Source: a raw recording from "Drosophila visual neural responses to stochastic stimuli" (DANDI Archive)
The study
The authors changed ion channel expression in single cell types of the fly motion-detection circuit, to ask how the timing of excitatory and inhibitory inputs bears on the speed tuning of the direction-selective cells T4 (light edges) and T5 (dark edges).

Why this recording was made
It is one of many from flies with manipulated or control input neurons. This living female overexpresses the potassium channel slowpoke in Mi1, which excites T4. T4 and T5 in the optic lobe carry GCaMP6f, brighter when calcium rises, imaged by two-photon at 930 nm. Left: fluorescence, fixed contrast. Right: dF/F against each pixel's 25th percentile in this clip, -56.9% (black) to +288.0% (white), dim pixels damped. The clip is the first 780 of 12762 raw frames, 4 averaged per frame: 195 frames, 0-59.69 s at the stated 13 Hz (the series header says 3 Hz, taken as an error). Visual stimuli were used in the session, but what was shown here is not stored. Scale and orientation are unknown. Stored frames appear already motion-corrected, so black margins or jumps may occur; stripes or uniform flicker are probably stray stimulus light. It was not chosen for its content and may be uneventful.

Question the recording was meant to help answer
How do T4 and T5 calcium signals behave during visual stimulation when Mi1 is altered?

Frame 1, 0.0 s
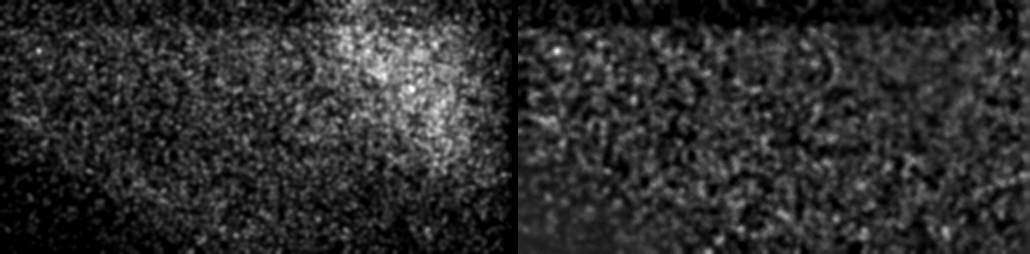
T4 and T5 are the fly's first direction-selective neurons, and this field of optic lobe neuropil holds their GCaMP6f-filled processes. From other work, T4 dendrites lie in medulla layer M10 and T5 dendrites in the first lobula layer, and both send axons to four lobula plate layers, one per preferred direction. T4 computes the motion of light edges by combining excitation from Mi1 and Tm3 with differently timed and spatially offset inhibition, including from Mi4 and CT1. Here Mi1 carries extra slowpoke, a calcium-activated potassium channel that probably repolarises it sooner and shortens its drive to T4, which could shift T4's speed tuning. T5 gets its main excitation from OFF-pathway Tm cells, so it should be less directly affected.

At this moment the population appears to be near rest. One patch of neuropil fluoresces far more than the broad, dim tissue beside it, but the dF/F there is low and even, so the patch probably reflects dense labelled processes or high resting signal, not a calcium response. Elsewhere dF/F is fine speckle without any coherent layer or column, as expected from photon noise in dim tissue. Which neuropil the bright patch belongs to, and whether a stimulus is on, cannot be told.

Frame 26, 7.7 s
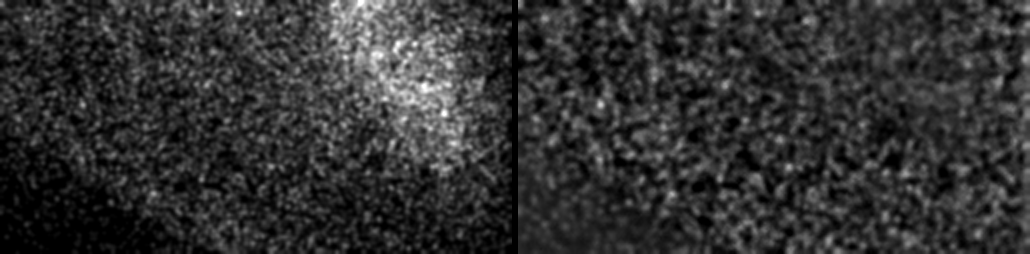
The T4 and T5 processes stay near their resting calcium level over these 7.7 s, with no response that stands out from noise. The densely labelled patch keeps its brightness and outline while its dF/F remains low and even. GCaMP6f signals usually fall within about a second once calcium drops, so this steadiness supports the earlier reading of dense labelling or high resting signal rather than a passing response. In the dimmer neuropil, single bright specks appear in different places each time and do not persist or join into a layer or column, as photon noise would.

This quiet fits what is known of T4 and T5, which respond weakly unless an edge crosses their small receptive fields in the preferred direction. Probably no effective motion reached the cells imaged here, though small or brief responses could be lost in the noise. Without a known stimulus, the silence cannot be credited to slowpoke weakening Mi1's drive.

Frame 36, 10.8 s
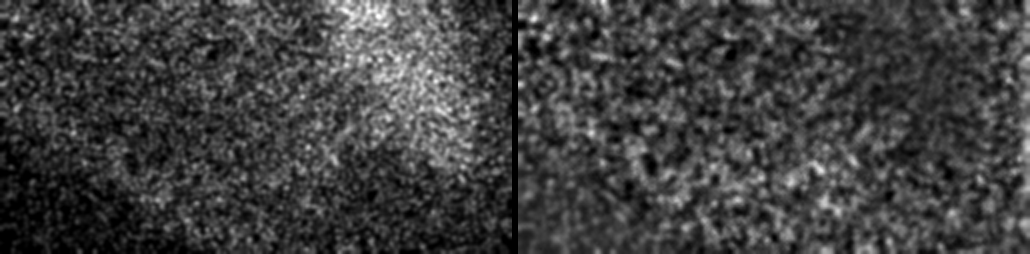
T4 and T5 stay quiet until about 10.5 s, but a visual stimulus has probably begun. From about 9 s the whole field brightens evenly, and by 10.8 s the darkest corner, where little or nothing is labelled, has gained about as much as the neuropil. Calcium rising in T4 and T5 could not lift unlabelled tissue, so this is probably stray light from a display growing brighter. It adds to every place alike, and so raises dF/F most where resting fluorescence is low. Specks in the dim neuropil still change place, as photon noise would.

At 10.8 s a loose patch of dim neuropil along the lower border of the densely labelled one rises slightly more than this background. It is only just above noise and could be the earliest calcium entry into T4 or T5 processes there. The dense neuropil also slips sideways by about 1% of the field's width, which could blur its border, so this one moment does not decide.

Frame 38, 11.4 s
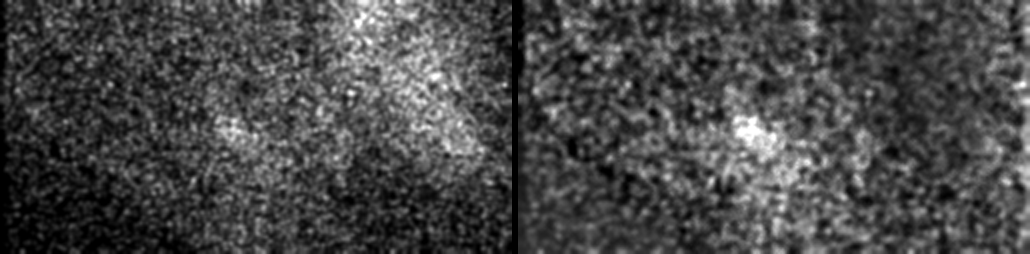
A group of T4 or T5 processes takes up calcium, the first response of this clip. At 11.1 s a compact focus rises in the dim neuropil just beside the densely labelled one, reaching roughly three times its resting fluorescence above rest once the even background light is set aside. By 11.4 s the strongest signal lies about a tenth of the field's width farther from the dense neuropil, with weaker elevation behind it. This fits neighbouring columns recruited in turn, as when an edge crosses adjacent receptive fields.

Movement is a poor explanation. The dense neuropil slides by only about 2% of the field's width and keeps its internal pattern, so no new depth has come into focus. Background light is still climbing everywhere, so the edge is probably a bright one entering the display. T4 responds to brightness increments and T5 to decrements [PMC5582866], which makes T4 the likelier source. One fly without a control at hand cannot show what slowpoke in Mi1 changes.

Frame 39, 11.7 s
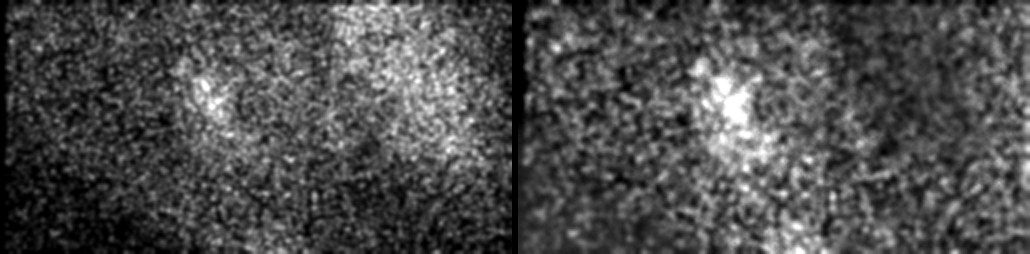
The T4 or T5 response grows as it travels across the neuropil. In 0.3 s the strongest signal moves farther from the densely labelled neuropil and becomes a larger, elongated cluster, about three and a half times its resting level above rest. Where the focus began at 11.1 s the signal is already falling, as calcium clearance and GCaMP6f decay would allow. That order, rise ahead and decay behind, is what successive columns would show as an edge sweeps over their receptive fields.

A second patch brightens at the lower edge of the field, along the thin labelled strip that borders the darkest corner. It may be another layer of T4 or T5 processes viewing the same part of the visual field. The densely labelled neuropil shows little change of its own and only a small sideways slip, so the response is local. The background light keeps rising, which favours a bright edge and therefore T4, though its size cannot be tied to slowpoke in Mi1.

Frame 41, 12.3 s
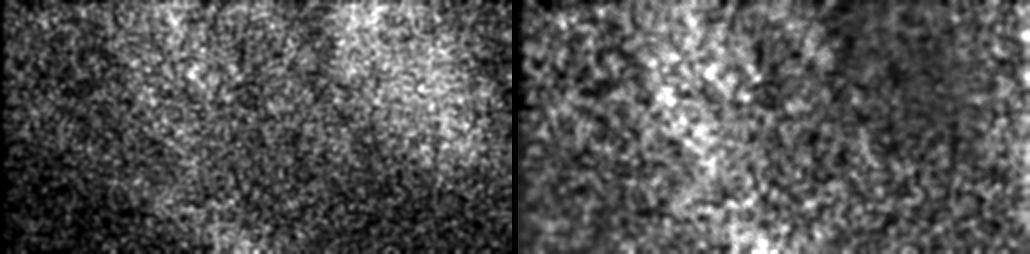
The wave of T4 or T5 activity keeps advancing and spreads along the neuropil. At 12.0 s the strong cluster lies farther from the densely labelled neuropil than at 11.7 s, and by 12.3 s it has become a long, uneven band reaching from the upper edge of the field to the patch at its lower edge. The site beside the dense neuropil where the response began is back near rest, so each group of processes is active for well under a second.

A band that is long across the direction of travel fits an extended edge, which reaches a row of columns at the same time. Its peak is lower than at 11.7 s, so these columns may be driven less strongly or be less densely labelled. The thin labelled strip beside the darkest corner now brightens too, perhaps as a second retinotopic layer. The dense neuropil does not share the rise. Background light is still climbing, consistent with a bright edge filling more of the display.

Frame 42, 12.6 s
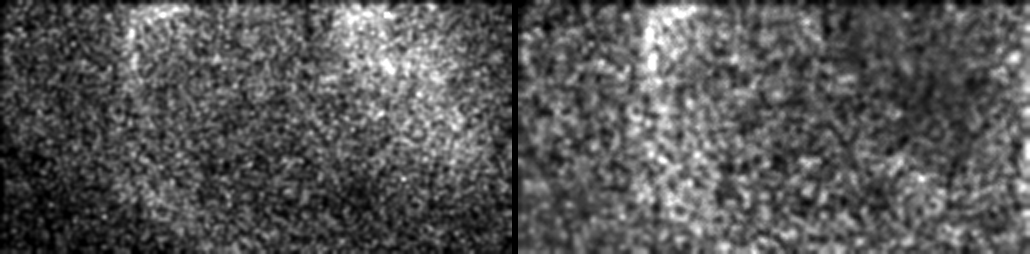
The front of T4 or T5 activity has reached the far part of the dim neuropil, well away from the densely labelled one. In 0.3 s the broken band gives way to a thinner, curved line of raised signal, sharpest near the upper edge of the field and continuing down toward the bright strip beside the darkest corner. It lies farther along the path the focus has followed since 11.1 s, so the same wave has probably recruited the next columns.

The columns behind are falling quickly, and those where the response began have already returned to rest. Local signals here last about 0.7 s at half height, which is short enough for GCaMP6f to leave little trail. The curve may follow a row of columns that view the same stretch of the edge. The dense neuropil keeps its internal pattern with a slight sideways slip, which explains the mild rise along its lower border and gives no sign of a change in depth.

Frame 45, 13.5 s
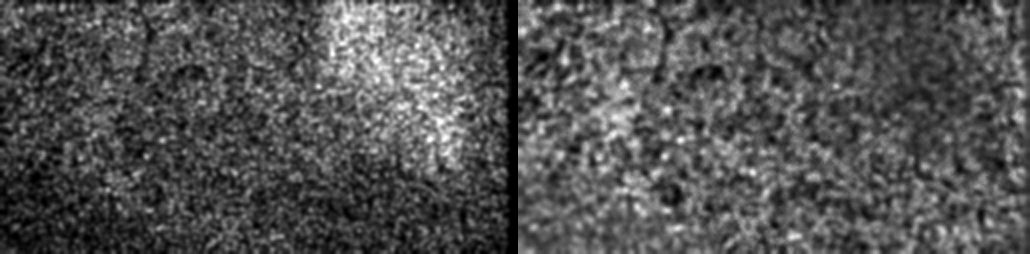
The wave of T4 or T5 activity leaves the far side of the neuropil and dies away. At 12.9 s it is a broken arc whose strongest part lies along the thin labelled strip bordering the darkest corner. By 13.2 s only a faint arc remains, and at 13.5 s a weak, diffuse rise persists on the far side while the strip is back near rest. The main crossing took about 2 s, from beside the densely labelled neuropil to this outer border.

The steady outward progress fits columns mapped in order across the neuropil and an edge moving at constant speed over them. The last columns fade where they lie, as calcium clearance and GCaMP6f decay predict. The dense neuropil slips back to its former place as the wave ends, but its small displacement cannot account for an arc that crossed much of the dim neuropil. Background light has now nearly stopped rising, as expected if a bright edge has almost filled the display.

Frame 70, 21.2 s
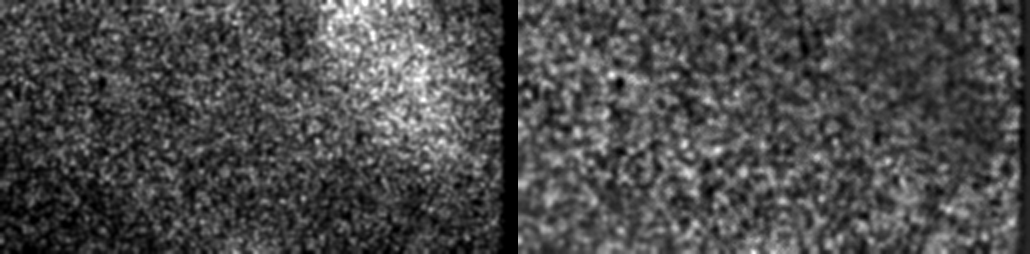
T4 and T5 fall silent under steady light. The weak rise left at 13.5 s is gone by about 14.5 s, and no group of processes responds after that. The whole field stays brighter than at the start, but by the same amount in the dense neuropil, the dim neuropil and the unlabelled corner, so this is probably stray light from a bright display and not raised calcium. It lifts dF/F most in dim tissue and barely in the dense neuropil, whose resting fluorescence is high.

This is what direction-selective cells should do: they answer an edge passing through their receptive fields and then return to rest while the brightness stays constant. The densely labelled neuropil keeps its outline with only small shifts, and specks in the dim neuropil change place as photon noise would. Near 21 s the light may just be starting to ebb. The silence shows no sustained drive to T4 through Mi1, but it does not reveal what slowpoke alters.

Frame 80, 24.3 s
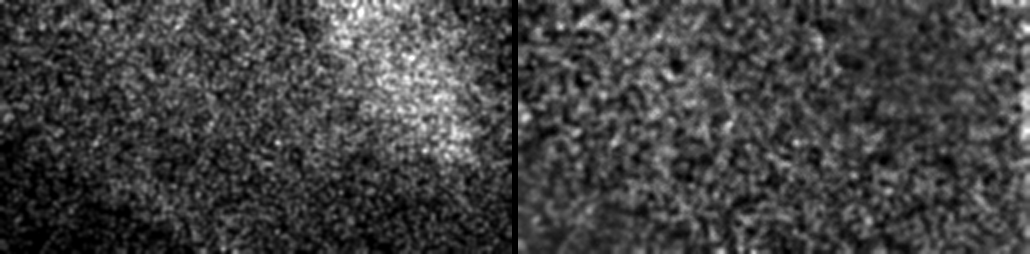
A weaker wave of T4 or T5 activity crosses the neuropil, this time while the background light is falling. A small focus appears beside the densely labelled neuropil at 22.8 s and is clearest at 23.1 s, about one and a half times its resting level above rest. It then spreads to the middle of the dim neuropil by 23.4-23.7 s and to the far side by 24.0-24.3 s. It follows the same course, in the same direction, as the wave at 11-13 s, but at about half its peak.

The light fell evenly across the field from about 21 s, including the unlabelled corner, so the stimulus is probably a dark edge replacing the bright one. T5 responds to brightness decrements [PMC5582866], which makes T5 the likelier source here. Its main inputs bypass Mi1, so this wave says little about slowpoke. The raised signal at the field's edge is not calcium: the black correction margin has withdrawn there, so tissue is compared with a partly empty baseline.

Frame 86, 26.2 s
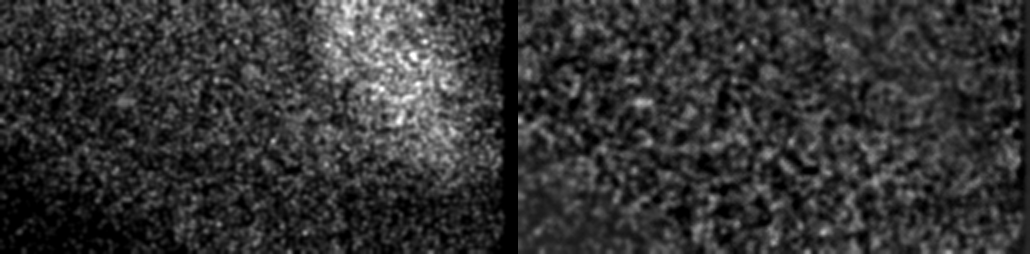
T4 and T5 return to rest as the stimulus light fades. A last weak rise on the far side of the dim neuropil at 24.3-24.6 s is gone by 24.9 s, which ends the wave that began at 22.8 s. The even background then falls to its starting level by about 26 s, in the unlabelled corner as much as in the neuropil. This explains why the dim neuropil looks darker in dF/F: a display has probably gone dark, while calcium in particular columns has not dropped below rest.

At 26.2 s one small, oblong spot in the dim neuropil stands out a little from the specks. It is seen only once, and similar bright points at 24.9 s vanished at once, so it is probably noise. The densely labelled neuropil shifts slightly as the black margin beside it widens again, and the raised signal at that edge disappears with it. As under steady light, the cells do not keep responding once the edge has passed.

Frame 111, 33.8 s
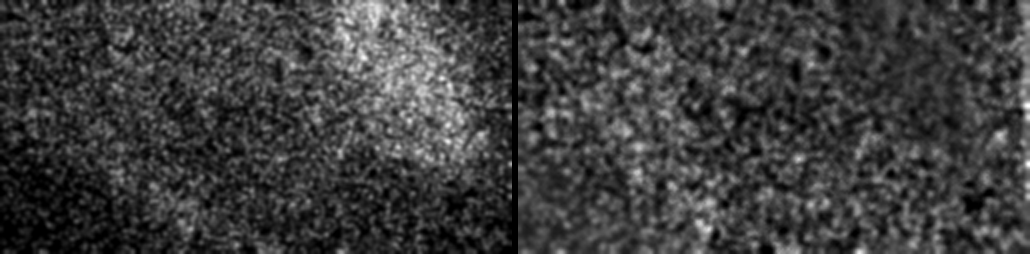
T4 and T5 rest through the dark period, then begin a new response as the light returns. From 26.2 s to about 33 s the even background stays at its floor and no group of processes rises above noise; the oblong spot of 26.2 s is absent at 27.4 s. Near 33.2-33.8 s the whole field starts to brighten again, corner included, which probably marks another bright edge entering the display.

By 33.8 s a loose band of dim neuropil rises beyond that background. It lies on the far side, along the border with the darkest corner, and includes the thin labelled strip there. The wave at 11 s ended in this place, so if the band is its counterpart, an edge is now reaching those columns first. The densely labelled neuropil keeps its net brightness. Stray light alone could not produce the band, because light adds evenly to the field. With only its first moments visible, neither its course nor any effect of slowpoke in Mi1 can be read.

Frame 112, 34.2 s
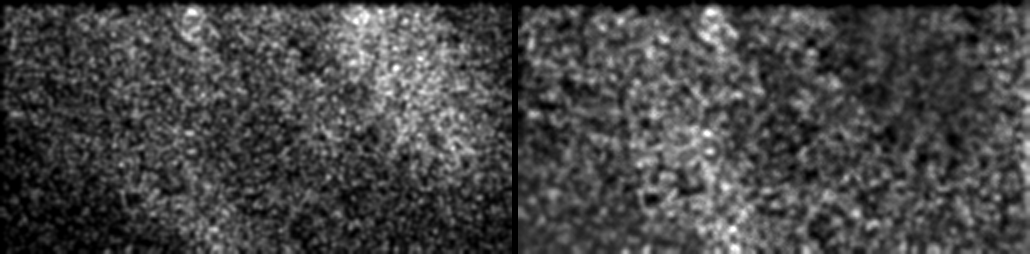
The T4 or T5 response strengthens and moves inward, toward the densely labelled neuropil. Within 0.3 s the loose band becomes narrower and clearer and shifts away from the darkest corner, while the thin labelled strip there stays raised. A small ring-like bright spot appears near the upper edge of the field, where signal has also risen strongly. The wave at 11-13 s moved the opposite way, so the edge is probably crossing the fly's visual field in the reverse direction.

Columns recruited in turn explain this better than movement. A black margin opens along the upper edge, so the correction has shifted the image, but the densely labelled neuropil keeps its internal pattern and slips by only about 2% of the field's width. The background light goes on rising evenly, which again fits a bright edge and favours T4. Different T4 subtypes prefer opposite directions, so partly different cells may be responding now, although the layers cannot be told apart here.

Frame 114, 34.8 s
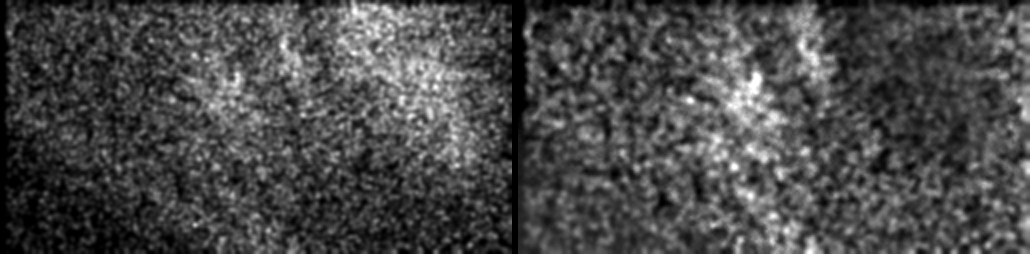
The inward wave of T4 or T5 activity peaks at 34.5 s and moves on toward the densely labelled neuropil. The strongest signal forms a compact cluster in the upper part of the dim neuropil, about three times its resting level above rest, and by 34.8 s it lies closer to the dense neuropil and is slightly weaker. The band below it and the patch at the lower edge shift the same way. A second streak sharpens beside the dense neuropil at the same moments and may be another layer of processes viewing the same part of the visual field.

This is nearly as strong as the wave at 11-12 s but runs in the opposite direction, while the light rises in both. A bright edge moving first one way and then the other would do this, with T4 as the likelier source. The densely labelled neuropil slips sideways in the same direction in both episodes, so its small movement cannot explain waves that travel oppositely. The strong response shows that T4 is probably still driven despite slowpoke in Mi1.

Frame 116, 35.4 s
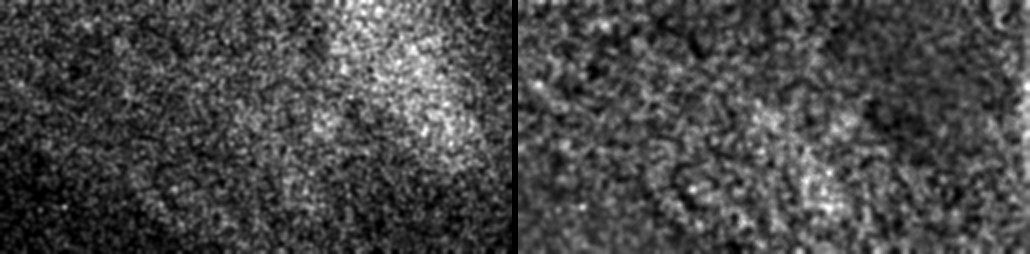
The wave of T4 or T5 activity reaches the border of the densely labelled neuropil and weakens. At 35.1 s the compact cluster has loosened and moved farther from the upper edge, and by 35.4 s only separate patches remain, close to the dense neuropil where the wave at 11 s first appeared. The far side of the dim neuropil is already back near rest. The signal therefore rises and falls in order along the whole path, as columns would under an edge moving at constant speed.

Calcium clearance and GCaMP6f decay account for the fading, since each site stays active for only about half a second. The densely labelled neuropil also slips back as the correction margins withdraw, but over a much shorter distance than the wave has travelled. The sequence mirrors the earlier bright-edge wave: there a focus came first and the long band later, here the band came first. That reversal is what opposite directions of motion over the same columns should give, and weakens movement as the cause.

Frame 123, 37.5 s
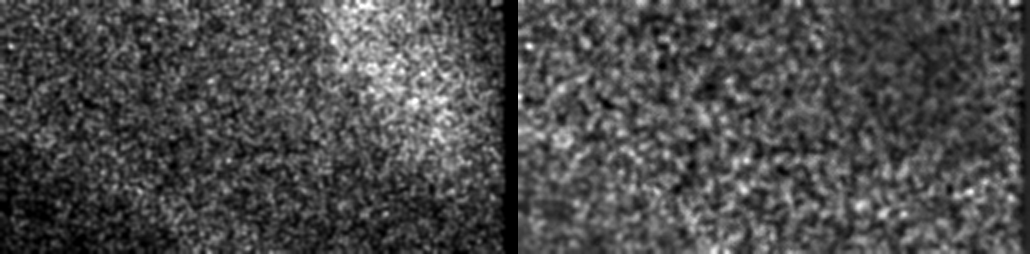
T4 and T5 return to rest once the inward wave has passed. Only a diffuse trace remains beside the densely labelled neuropil at 35.7 s, and it can hardly be told from noise by 36.0 s. The crossing lasted about 2 s, close to the time taken by the outward wave at 11-13 s, which suggests edges of similar speed moving in opposite directions.

The background light keeps rising evenly after the response has ended, so the edge has probably left the part of the visual field these columns view but is still filling the display. This separates the two signals: brightness alone drives no lasting calcium rise, while motion through the receptive fields does. From 36.0 to 37.5 s specks of dF/F change place without forming a column or layer, and a very bright point at 36.0 s is seen only once. The black margin reopening beside the dense neuropil at 37.5 s brings no response with it, so small corrections alone do not create such waves.

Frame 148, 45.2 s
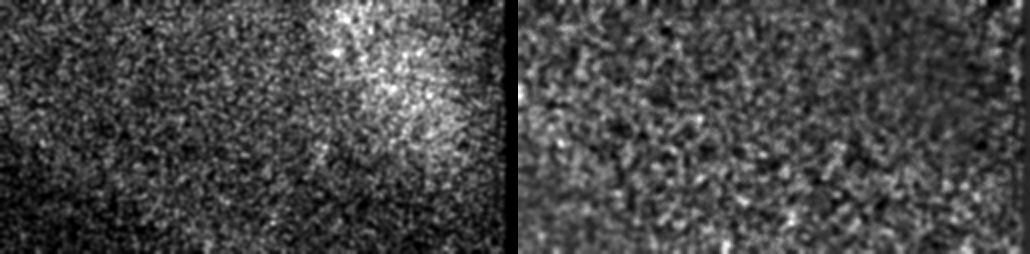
T4 and T5 stay at rest under steady bright light, with no group of processes responding over these 7.7 s. The even background reaches a plateau near 38-39 s and holds it until about 45 s, in the unlabelled corner as much as in the neuropil. The raised dF/F of dim tissue is therefore probably stray light from the display. This repeats the silence of 14-21 s: the cells answer a moving edge and ignore constant brightness.

Specks in the dim neuropil keep changing place. Even the sharpest, such as a point beside the densely labelled neuropil at 41.2 s, do not persist, so photon noise explains them. The dense neuropil keeps much the same outline while the black margin beside it withdraws and reopens, and again these small shifts produce no band or focus. By 45.2 s the light may just be starting to fall. Bright-edge waves began at about 11 s and 34 s, so the stimulus may cycle roughly every 23-24 s.

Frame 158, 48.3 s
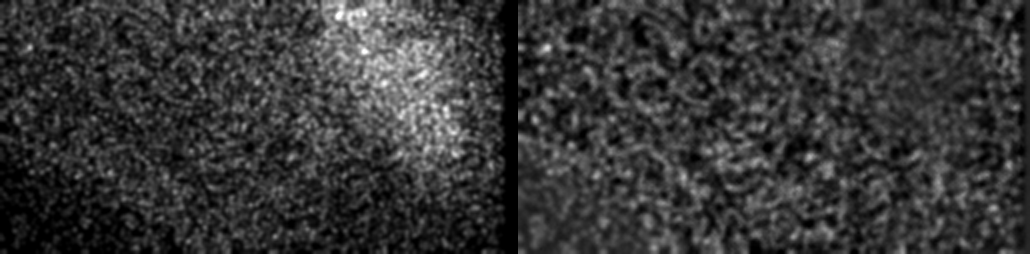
A weak wave of T4 or T5 activity crosses the dim neuropil toward the densely labelled one as the background light falls. Raised signal appears on the far side and near the upper edge at 46.2-46.5 s, reaches the middle of the dim neuropil by 46.8-47.1 s, and gathers beside the dense neuropil at 47.4 s. At 47.7 s it forms a small, broken ring there, about one and a half times its resting level above rest; a remnant persists at 48.0 s and is gone by 48.3 s. The ring is thus the end of the wave, perhaps a few active processes around an unlabelled gap.

The course matches the inward bright-edge wave of 34-35 s at roughly half its peak. Light falls evenly everywhere from about 45 s, so this is probably a dark edge moving in that same direction, with T5 the likelier source. The dense neuropil broadens briefly at 47.7 s, so movement may blur the ring, but not create the 2 s progression before it. T5's main inputs bypass Mi1.

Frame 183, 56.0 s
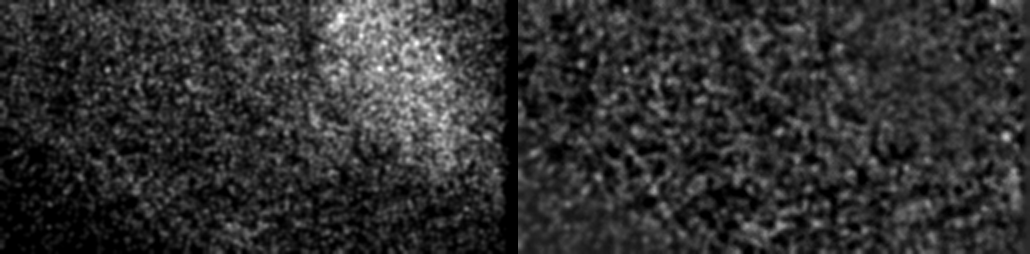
T4 and T5 rest in the dark, with no response over these 7.7 s. The even background falls to its floor by about 49 s and stays there, so the display has probably gone dark and no edge is moving through the receptive fields. The ring seen at 47.7 s does not return. Specks of raised dF/F in the dim neuropil keep changing place, and none builds into a column or layer.

The faint line near the darkest corner at 53.5 s is the thin labelled strip along the neuropil's outer border, which stands out better when stray light is low. Its own fluorescence does not change beyond noise here, so it shows no calcium entry. The densely labelled neuropil keeps its pattern, with small shifts only. Rest in darkness resembles rest under steady light, which supports the view that these cells signal moving edges and not brightness. On a cycle of 23-24 s, another bright edge would be due near 57-58 s.

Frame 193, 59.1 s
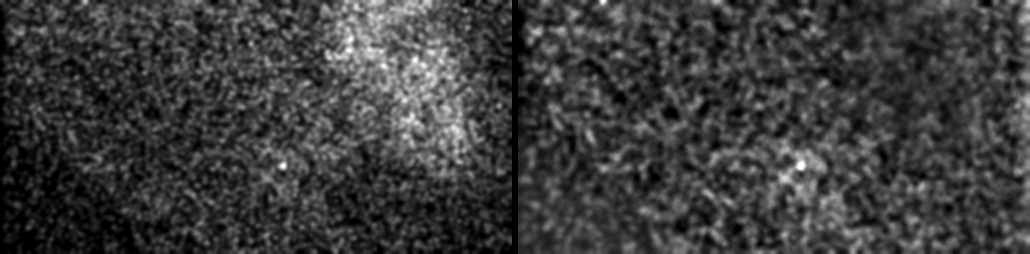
A new wave of T4 or T5 activity begins as the light returns. The cells stay at rest until about 58.5 s, while the even background has been rising since roughly 57.5 s, in the unlabelled corner as well. At 59.1 s a small area of dim neuropil just below the densely labelled one rises clearly above this background, to about one and a half times its resting level above rest. The sharp point at its centre could be noise, but the diffuse rise around it covers many pixels.

The response starts where the bright-edge wave of 11.1 s started, and about 2 s after the light began to rise, as it did then. A third bright edge, moving in the first direction again, is therefore the likely cause, with T4 the likelier source. The light also returns close to the expected time on a 23-24 s cycle. The densely labelled neuropil slips sideways by about 2% of the field's width, too little to explain a separate focus. One early moment says nothing about slowpoke in Mi1.

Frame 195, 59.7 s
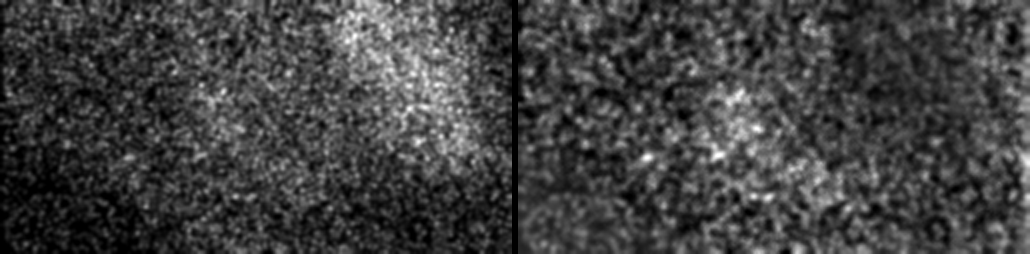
The new wave of T4 or T5 activity moves outward, away from the densely labelled neuropil. The sharp central point of 59.1 s is gone by 59.4 s while the diffuse rise around it widens. By 59.7 s the strongest part lies nearly a fifth of the field's width farther from the dense neuropil and closer to the upper edge, with a weaker stretch left behind. Columns recruited in turn, with calcium and GCaMP6f decaying behind them, produce such a trail.

The path and direction match the wave of 11-12 s, and the background light is rising as it did then, so this is probably a bright edge moving in that direction again. Its signal so far is about half as strong, but the wave is cut off by the end of the clip before its peak can be known. The dense neuropil slips a little sideways and keeps its pattern, which makes movement an unlikely cause. Repeated waves show that T4 is probably still driven in this fly; whether slowpoke in Mi1 changes their timing needs controls.

